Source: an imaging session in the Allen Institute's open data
# A few degrees of gaze change which deep visual cortex cells answer a picture

One neuron in this recording looks hopelessly unreliable. It answers just one of eight photographs, strongly on some occasions and not at all on others. Yet it is a precise cell. It responds when the mouse's eye rests within a window a few degrees wide, and falls silent when the eye points to either side. Eye position alone predicts 60% of its flash-to-flash variation.

It is the extreme case, but it has company. In this patch of primary visual cortex, the direction of gaze predicted responses better than running, pupil size or elapsed time. A single eye movement altered the population's pattern more than half an hour of viewing did. Gaze even made some cells seem to be suppressed by running when they were in fact boosted by it.

## The circuit and the experiment

Each neuron in primary visual cortex analyses a small region of the retinal image, its receptive field. The cells here are excitatory neurons 375 micrometres deep, around the transition from layer 4, which receives much of the input from the thalamus, to layer 5, a main output layer. A two-photon microscope followed 118 of them in one plane, 31 times a second, using the calcium indicator GCaMP6f. "Activity" and "firing" below mean calcium events inferred from fluorescence, which miss many single spikes.

The mouse, an adult female, had been trained to lick when a repeatedly flashed picture changed. On this day the spout was withdrawn and she simply watched, head fixed, on a running disc. The eight pictures were still new to her: she had trained on another set and had seen these in only one earlier session. For an hour a picture appeared for 250 milliseconds, followed by 500 milliseconds of grey. It changed 356 times, typically after a series of twelve flashes, and 194 flashes were omitted. Five minutes of grey came before and after, and ten repeats of a 30-second film ended the session. She ran during 62% of flashes, at about 24 centimetres per second.

The basic response was conventional. Fluorescence began to rise about 80 milliseconds after a picture appeared, and firing peaked near 200. Ninety-eight cells (83%) distinguished among the pictures, and 50 of these had no second picture that drove them even half as well as their best. The typical selective cell produced a detectable event on only 10% of flashes of its best picture. Together, though, the cells' fluorescence identified the picture on 84% of single flashes, against a chance level of 12.5%.

## 1. Eye position switches cells on and off

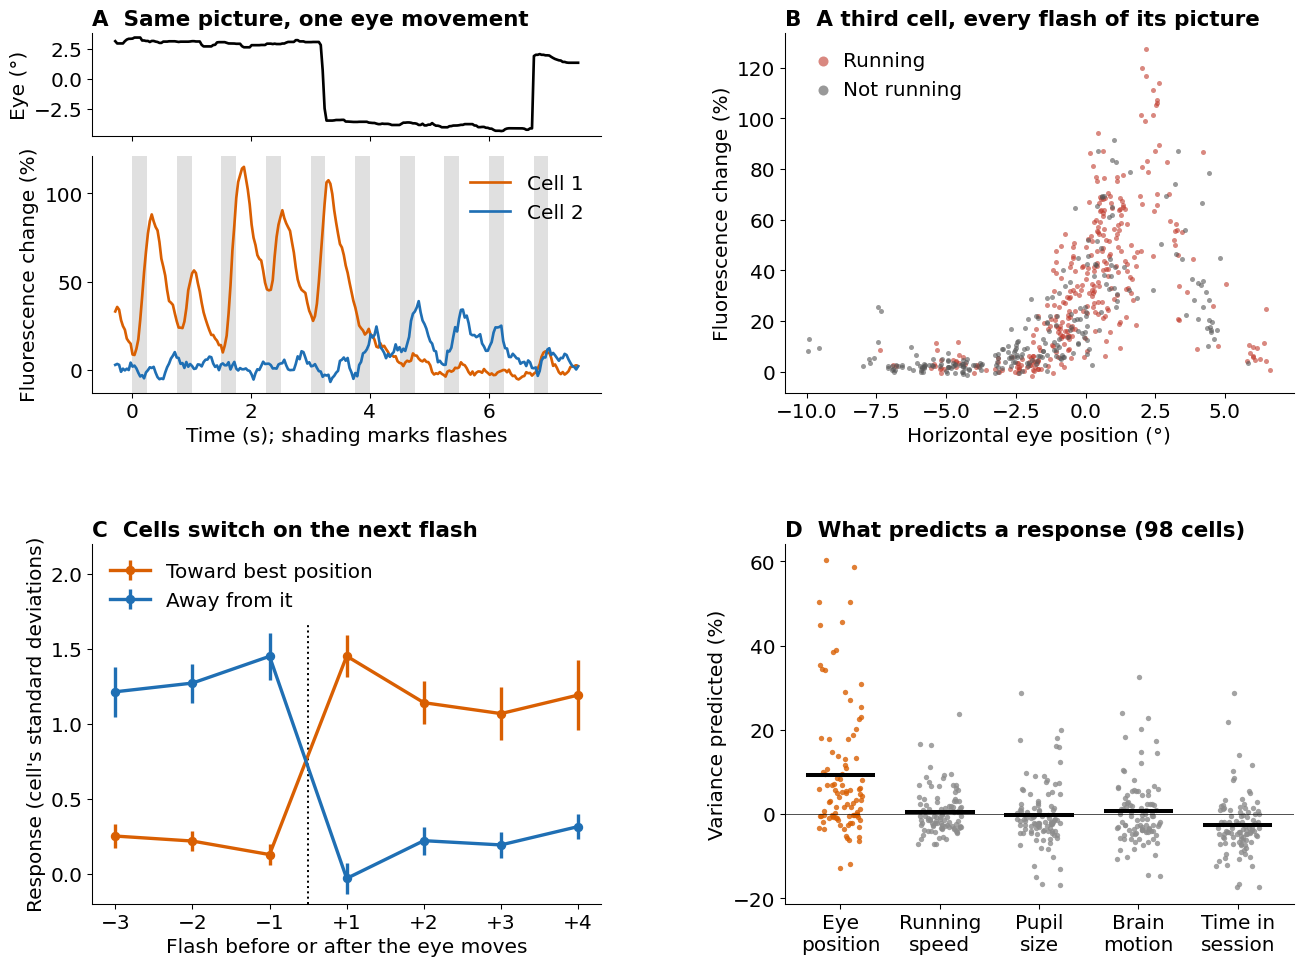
The eye spent 90% of its time within a range of about 10 degrees horizontally and 3 vertically. It drifted slowly and jumped about three times a minute, typically by 5 degrees. These angles are estimated from the size of the eye, but they resemble the horizontal saccades of 6 to 7 degrees reported in head-fixed mice (King and colleagues, eNeuro, 2023).

In panel A the picture stays the same while the eye jumps at about three seconds. One cell stops responding and another starts. Panel B shows the neuron of the opening paragraph.

Horizontal eye position influenced 51 of the 98 selective cells, beyond what running, pupil size, brain motion and time could explain. On picture series withheld from the fit, it predicted on average 9% of the variation in a cell's fluorescence response to its best picture (panel D), and about 3% of that in its sparse firing. For fluorescence, running speed and pupil size together predicted about 3%, and brain motion under 1%. Most variation therefore remains unexplained, and the effect is concentrated in a minority: in the median cell gaze predicted only 4%.

In 29 cells, here called gaze-sensitive, eye position predicted more than 10%, with a median of 25%. At their worst eye position these cells gave only about a tenth of their best response. A shift of roughly 2 degrees from the best position took them halfway to that floor. They switched on the first flash after the eye moved and then stayed switched (panel C). Of 80 eye movements expected to change their responses, 74 did so in the expected direction.

The dependence was just as strong when only running periods counted. It weakened but survived, at a median of 14%, when everything a cell shared with the surrounding mesh of axons and dendrites, the neuropil, was discounted.

The probable mechanism is simple: moving the eye slides a different piece of the photograph into the receptive field. The best evidence is that the dependence mostly belonged to the picture. A cell's curve of response against eye position repeated well for the same picture (correlation 0.90) but hardly carried over to its second-best picture (0.16). On a grey screen, when the cells were admittedly quiet, eye position predicted under 1% of the typical cell's variation. However, of twelve cells with strong gaze effects for two pictures, seven favoured similar positions for both, so an internal signal of eye position may contribute.

Gaze also made some cells fluctuate together. Among gaze-sensitive cells sharing a best picture, pairs that favoured similar eye positions had a flash-to-flash correlation of 0.46, and pairs with opposed preferences had −0.21. Without the part predicted by gaze, these became 0.28 and −0.01. Part of their apparent cooperation, and nearly all their apparent competition, comes from looking through the same moving eye. Across all pairs sharing a best picture, the mean correlation was only 0.06 and gaze did not account for it. A recent preprint finds a larger role for tiny eye movements in marmosets (bioRxiv, 2026, PMC13738441).

## 2. Preferences withstand the hour better than they withstand a glance

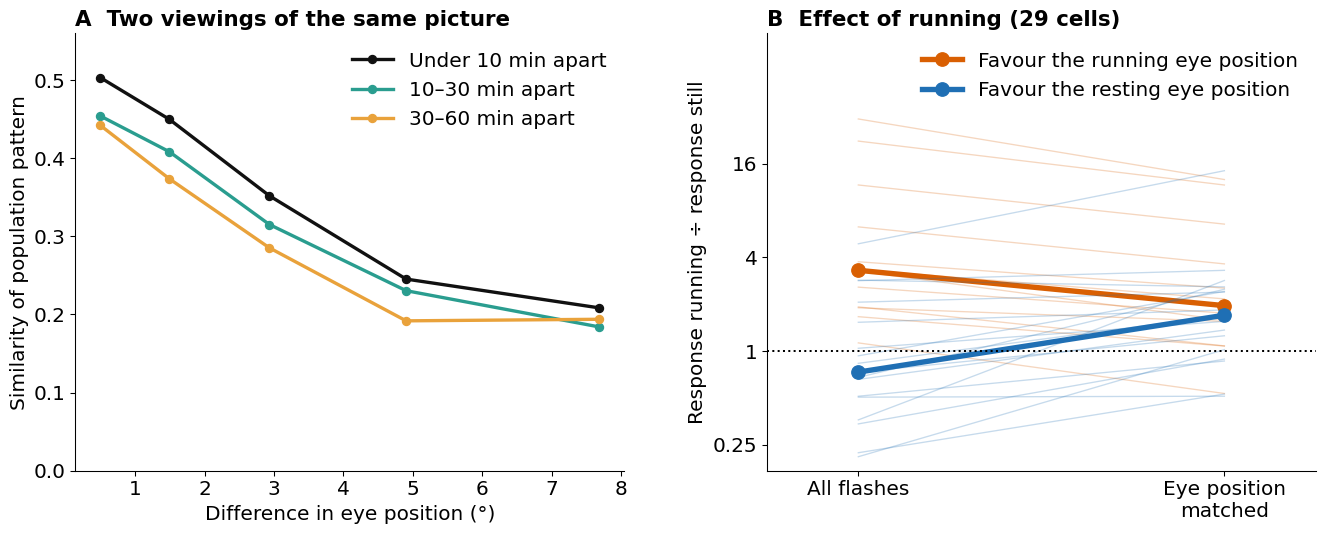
When a picture returned within ten minutes and the eye was within a degree of its earlier position, the two population patterns correlated at 0.50 (panel A). After 30 to 60 minutes, with the eye again in the same place, they still correlated at 0.44. With the eye more than 6 degrees away, the correlation was 0.21 even within ten minutes. Patterns for different pictures were unrelated.

Single cells behaved likewise. About 67 of the selective cells kept the same best picture between two random thirds of the series, which sets the limit imposed by noise. Sixty-three, nearly as many, kept it between the first and last thirds of the hour. Only 39 kept it between the two outer thirds of the eye's range. A readout of picture identity learned on one side of that range was 79% correct there and 54% correct on the other side. The code thus tolerates some displacement, at a large cost. Two of the eight pictures were nearly immune, but these also drove the surrounding tissue most weakly.

Time did matter for response size. Activity during running fell by 35% from the first twenty minutes to the last, while overall brightness fell by 4%. Firing on the grey screen while running was the same before and after, about 1.5 events per cell per minute, which argues against a loss of recording sensitivity. Habituation to the new pictures is plausible, but arousal also drifted: the running mouse's pupil widened by a quarter over the hour.

Other work shows that changes in behavioural state can pass for drift in a neural code (eLife, 2022, PMC9481246). In this mouse, gaze was a large source of apparent instability, and the underlying selectivity changed only modestly.

## 3. Running raises responses, and gaze disguises how widely

Running increased total activity 1.45-fold, and the median cell's response to its best picture about 1.75-fold. Pictures were identified on 90% of flashes during running and 73% at rest. Such gain is well known. It is usually attributed to neuromodulation and altered inhibition, although the interneuron circuit is debated (Pakan and colleagues, eLife, 2016). The pupil was 29% wider during running, so movement and arousal are not separable here.

This mouse also held her eye about 2 degrees to one side when she ran. That small shift split the gaze-sensitive cells into two apparent types (panel B above). The twelve that favoured the running side typically responded 3.3 times as strongly during running. The seventeen that favoured the resting side typically responded only 0.73 times as strongly, as though running inhibited them.

At matched eye positions the two types nearly merged, with gains of 2.0 and 1.7. The number of these cells that responded less during running dropped from eleven to five. Across all selective cells the gain stayed at 1.8. Running therefore has a real and widespread effect, while part of its diversity from cell to cell probably arises because a running mouse sees a slightly different part of the scene.

## 4. A new picture briefly recruits cells that do not prefer it

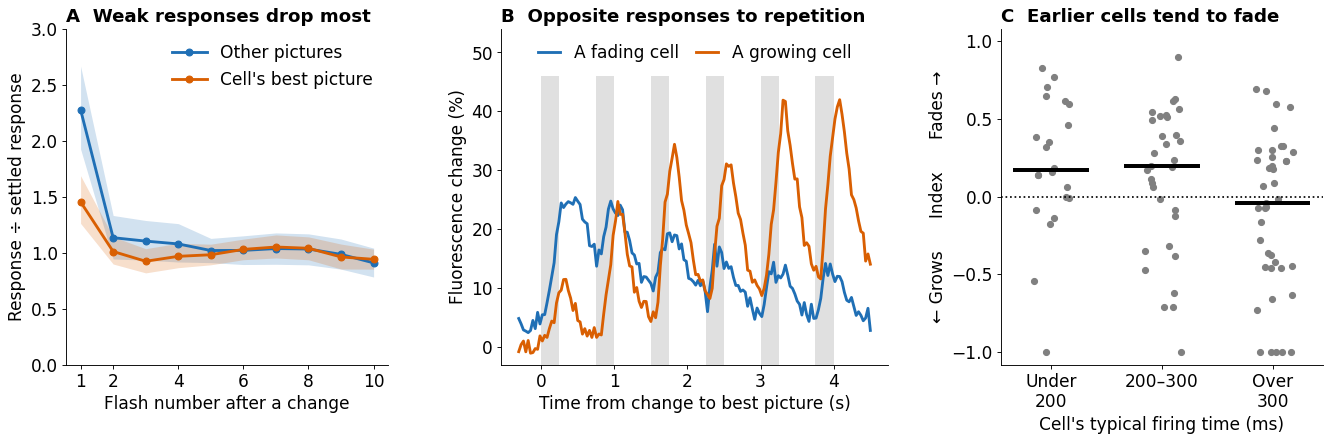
In its first third of a second, a changed picture evoked 1.9 times the activity of the flash before it. On average 5.5 cells produced an event, compared with 2.6. This happened without any reward, both at rest and during running, and the running mouse barely changed her speed or pupil size in response.

The extra activity came disproportionately from weak responses (panel A, where first and later flashes count equally in deciding a cell's best picture). Summed across cells, the first response to a best picture was about 1.5 times its settled level, measured on flashes five to ten. For the other pictures it was 2.3 times. Both had essentially settled by the second flash. The narrowing was modest: cells that preferred the picture supplied half the activity on its first flash and about 60% afterwards. In fluorescence the contrast was weaker and less consistent.

A slower memory lay beneath. The neuropil brightened by 4.5% for a picture last seen within 20 seconds, and by 5.6% for one absent for over a minute. The cell bodies showed the same trend weakly (correlation 0.14 with time away). Which picture came just before also mattered a little, accounting for about 6% of the remaining variation in the total response.

Depression of recently used synapses is the likely cause, and models built on it reproduce both neural responses and errors in this task (Hu and colleagues, PLoS Computational Biology, 2021). A modest loss of input would drop weakly driven cells below threshold while sparing strongly driven ones. The threshold for detecting calcium events could exaggerate that same effect.

## 5. Early cells tend to fade with repetition, while a few strong cells grow

The average for best pictures hides opposite behaviours (panels B and C above). Thirteen cells individually faded with repetition. Four grew, reaching about three to six times their first response within three to six flashes. The growth persisted in series during which the eye held still. Three of the four were among the ten most active cells in the field, so they carried much weight. Over the whole cycle of flash and gap, summed best-picture activity changed little between first and later flashes.

Timing loosely predicted which way a cell went (correlation about −0.3). Of 22 cells that typically fired within 200 milliseconds of picture onset, 16 responded more to the first flash, and the group's median first response was 1.4 times the settled one. Cells firing at 200 to 300 milliseconds were similar. The 41 that typically fired later showed no consistent fading, with a median ratio of 0.9. Two of the four growing cells were late, but two fired during the picture.

In the upper layers, fading and growing responses reflect different balances of inhibition from parvalbumin and somatostatin interneurons (Heintz and colleagues, Nature Communications, 2022). A guess for this deeper population is that early cells depend on depressing feedforward synapses, whereas growing cells are gradually released from inhibition. Calcium accumulating across flashes may inflate the measured growth.

## 6. Some cells report a picture after it has gone

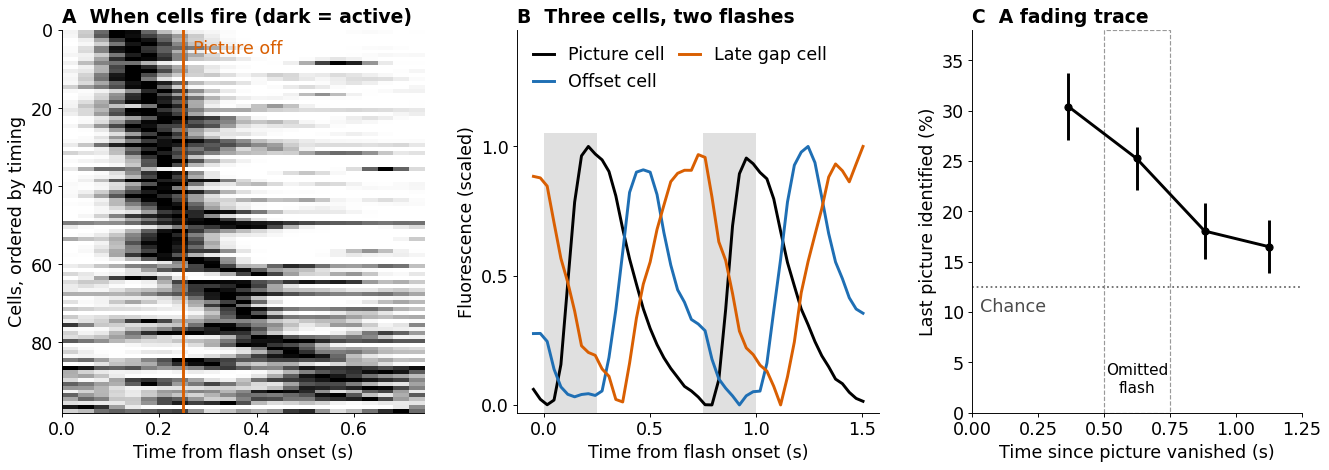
Cells fired at characteristic times throughout the cycle (panel A, where the order comes from half the series and the activity from the other half). Most peaked during the picture, but 36 of the 98 produced most of their events in the grey gap.

Lingering calcium can mimic late firing, so the firmest cases are eleven cells whose fluorescence fell while their picture was on and rose once it had vanished. Their firing peaked about 120 to 380 milliseconds after the picture ended. Some responded promptly to its disappearance, and others climbed until the next flash (panel B). They were selective: the median cell was 6.5 times as active after its best picture as after the others, and their preferences covered most of the eight pictures.

As a result, the grey screen carried a faint record of what had preceded it (panel C). Population firing in the last quarter-second of the gap identified the previous picture 30% of the time. When the next flash was omitted, accuracy was 25% during the missing flash and 16% about a second after the picture had gone. Without four cells whose signals were especially sustained, these figures were 22%, 20% and 13%, the last being chance.

The gap responses probably reflect rebound from picture-specific inhibition, or the local contrast reversal that occurs when a picture gives way to grey. They look more like an after-image than a held memory.

There was little sign of expectation. Total firing did not rise during an omission. Two cells did brighten reliably, but they fired on only 6% of omissions and may simply have escaped suppression by the flashes. The flash after an omission evoked about 1.2 times the usual response in both cells and neuropil, as expected if a longer pause lets synapses recover. Even interneurons of the VIP class, which ramp up during omissions of familiar pictures, do so little with new ones (Garrett and colleagues, eLife, 2020).

## 7. Most cells that ignore the pictures respond to the film

Twenty cells showed no dependable picture preference in their firing. As a group they were no more active during the flashes than on a blank screen, at 1.2 and 1.3 events per minute during running. Their recordings were about as noisy as those of the other cells.

The film raised their rate to 3.0 events per minute, and thirteen of the twenty fired at repeatable moments in it. These presumably needed motion, or a feature that eight still pictures never placed in their receptive fields. Four were highly reliable, with correlations above 0.7 between repeats. Across the whole field, 79 cells followed the film, and a cell's reliability for pictures said nothing about its reliability for the film (correlation −0.08).

Only seven cells, 6% of the total, showed neither a picture preference nor a repeatable film response, and only two if weaker fluorescence signals count. Completely silent neurons are largely invisible to this method, so the true unresponsive fraction may be higher.

## What this session adds

These measurements come from one plane in one mouse, and the mechanisms are inferences. With only one day in hand, nothing here can be assigned specifically to novelty or to passive viewing. The session does show that, in a sizeable minority of deep cortical neurons, part of the apparent caprice has an orderly cause. Which cells respond depends on the picture and on where the eye points, probably because that sets where the picture lands on the retina. Running scales those responses, and a single repetition trims the weakest most.

